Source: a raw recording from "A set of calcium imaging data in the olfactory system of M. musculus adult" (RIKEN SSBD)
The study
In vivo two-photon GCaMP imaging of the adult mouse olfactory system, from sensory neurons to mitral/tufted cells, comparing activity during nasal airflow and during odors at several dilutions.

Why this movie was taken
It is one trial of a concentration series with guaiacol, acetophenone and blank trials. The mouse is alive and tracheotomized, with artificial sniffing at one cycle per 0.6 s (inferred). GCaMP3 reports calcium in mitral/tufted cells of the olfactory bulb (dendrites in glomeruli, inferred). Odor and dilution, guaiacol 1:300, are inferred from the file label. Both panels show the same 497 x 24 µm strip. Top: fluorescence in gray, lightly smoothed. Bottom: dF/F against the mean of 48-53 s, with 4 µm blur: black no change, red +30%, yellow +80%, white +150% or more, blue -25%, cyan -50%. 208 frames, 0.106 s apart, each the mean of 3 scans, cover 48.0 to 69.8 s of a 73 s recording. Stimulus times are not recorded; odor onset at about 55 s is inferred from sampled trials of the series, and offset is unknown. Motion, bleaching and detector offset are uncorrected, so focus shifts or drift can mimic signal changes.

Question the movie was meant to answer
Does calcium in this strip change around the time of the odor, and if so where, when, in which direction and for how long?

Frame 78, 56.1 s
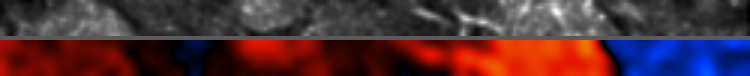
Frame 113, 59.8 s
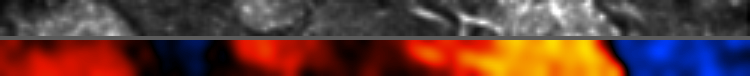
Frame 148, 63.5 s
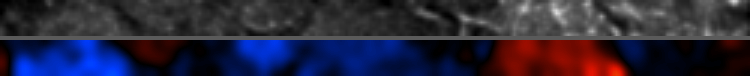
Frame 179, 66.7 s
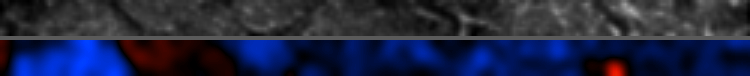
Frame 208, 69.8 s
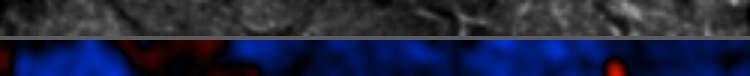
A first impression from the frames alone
Weakly excited tufts undershoot and partly lose their airflow rhythm after the probable odor offset. Seen: within about 1 s of 61.5 s these tufts drop from roughly 30% above to 15-18% below baseline. They stay low and keep less than half of their sniff swing, then regain about half of it by 69.8 s. The far end regains both level and rhythm at once. My earlier notes record no undershoot in a blank or 1:2700 guaiacol trial. Inference: receptor-neuron adaptation, lingering inhibition or afterhyperpolarization masks airflow drive in odor-activated glomeruli. The large tuft also loses some fine texture after 62 s, so an axial shift or blood-volume absorption is not excluded, although absorption alone would not reduce the fractional sniff swing.

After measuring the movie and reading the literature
Some glomeruli go quiet after odor ends
In one mouse, when a fairly strong smell stopped, about half of the imaged olfactory-bulb patches it had excited (8 of 16 patch-and-trial pairs) fell below their resting brightness and followed the airflow of each sniff less strongly for several seconds.

What cannot be tested here comes first: the cause. No receptor axons, reference dye, stimulus times or repeats are available, and each condition is one trial in one mouse.

What is seen is solid in the pixels. Resting fluorescence in this bulb strip follows artificial sniffing. After guaiacol 1:300, the large and middle tufts drop to about -39% and -34% on linearized gray (-18 to -20% and -17% on the display's dF/F), and their sniff swing falls to 35% and 19% of its pre-odor size, regaining about half by 69.8 s. The far end keeps 81-92% in the same frames. Moving the ROIs changes little. Sideways motion, saturation, repeated frames and dimming with detector offset do not explain it. Axial focus cannot be measured, but the dimming follows glomerular borders.

Across five movies, early undershoot with swing loss occurs in 8 of 16 excited patch-trials and 1 of 19 others. The same two tufts repeat it in 1 of 4 other movies, guaiacol 1:100, and lack it in the 3 where they were not net excited. With acetophenone, two other patches show it.

Half of the excited cases do not. In guaiacol 1:300 and 1:100 the first reader's 'weakly excited' fits: 6 of 6 weaker patches against 0 of 4 stronger ones. It fails at 1:2700 (0 of 2) and in acetophenone, where a +170% patch undershoots. So excitation is neither sufficient nor a simple predictor of depth.

The likely meaning is temporary loss of airflow-driven activity, which is known to feed basal glomerular calcium (PMC13116878). Receptor adaptation and bulbar inhibition are about equally likely: the large tuft fades during 1:100 odor, but acetophenone, blank and 1:2700 all suppress these tufts without net excitation. Against a single common state, equal levels gave different swings: in the middle tuft 69% in blank, 28% in acetophenone, 46-53% after guaiacol. The blank's own 25% dip shows that valve or air changes matter too.

Averaging and excerpting could not create the drop, but the excerpt ends before recovery, so the duration is a lower limit.

A by-product, shifted sniff phase outlasting the odor, appears in 5 of 16 excited and 0 of 19 other patch-trials, only 2 of them robust; lingering vapor may explain it.

The source paper was unavailable and may plot these traces. Nearest opened work, PMC8059884, reports adapting and below-baseline drive to mitral/tufted cells. Left as new, in the passages read, is the after-offset undershoot with loss of airflow rhythm: a new case of a known kind.

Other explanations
Intrinsic afterhyperpolarization: about 5%. Predicts deepest undershoot after strongest excitation; at 1:100 dendrites (+117%) and right tuft (+79%) have none, and across 16 excited patch-trials the trend is, if anything, opposite (rho 0.44, p 0.09).
Axial shift or focus: about 3%. Axial position was not recorded. Against: no lateral shift, glomerular edges, odor-dependent identity.
Blood absorption: about 2%. Should be smooth. Dimming plus detector offset would need true zero near 40% of baseline (0.086), but vessels read 0.021-0.029.
Bleaching: under 1%; abrupt, partly recovering.
Loss of artificial sniffing: excluded; far end and right tuft keep the rhythm in the same frames.
Valve or air-stream change: contributes. Blank suppresses these tufts by about 25% at 55-61.5 s, but they return to baseline at once. Trace odor in the blank is unknown.
Averaging, projection or excerpting: the movie is a single plane, so no projection. 3-scan means at 0.106 s slightly shrink a 0.6 s swing equally throughout, and the 4 µm blur only affects the lower panel. Neither creates a drop. The excerpt (48.0-69.8 s, baseline 48-53 s) hides earlier history and the end of recovery, so 8 s is a minimum. Out-of-plane and neighbor light can mix patches.

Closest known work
All were opened and read only as keyword passages.
NEAREST: PMC8059884, glutamate and calcium imaging on mitral/tufted dendrites. Same: more adaptation at higher concentration; calcium suppression with glutamate below baseline, attributed to reduced drive (OSN adaptation, receptor inhibition or less external tufted drive). Left as new: undershoot after offset in previously excited glomeruli, with loss of airflow rhythm; not in the passages read.
PMC8474650: output adapts beyond sensory input, glomerulus-specific suppression; tests repeated odor pulses.
PMC13116878: basal glomerular calcium is partly airflow-evoked; maps of resting level, no offset data in the passages read.
PMC6397952: mitral/tufted spikes signal concentration decrements within a sniff.
PMC3610170: glomerular calcium habituates; offset responses can follow sniff changes, here imposed.
PMC4219419: occasional mitral off-responses, none in tufted cells.
PMC3578271: juxtaglomerular OFF responses are calcium rises.
PMC4585128 (no match; abstract): habituation from reduced peripheral input.
PMC4672005 cites a 2013 PNAS 'odor afterimage' paper, not opened, possibly closest.
PMC11908152, PMC3027679, PMC7335155 opened; nothing relevant found.

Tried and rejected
Imageio missing. Motion, saturation, repeated frames, absorption tested and insufficient. One level-swing curve for all causes: rejected as a strict rule. Texture test failed in the middle tuft. My earlier dismissal of 'weakly excited' was too strong: in guaiacol 1:300 and 1:100, patches at +26 to +65% show early undershoot with swing loss 6/6, those at +79 to +123% 0/4; but guaiacol 1:2700 is 0/2 at +30 to +32%, and acetophenone gap does so at +170%. Small declines past 3 SD also occur in controls (middle tuft, blank -7.6%, 1:2700 -10.3%), so drift of that size is not undershoot. Raw phase advance rejected, because blank drifts 30-45 degrees too. Brightness not compared across movies (display limits may differ).

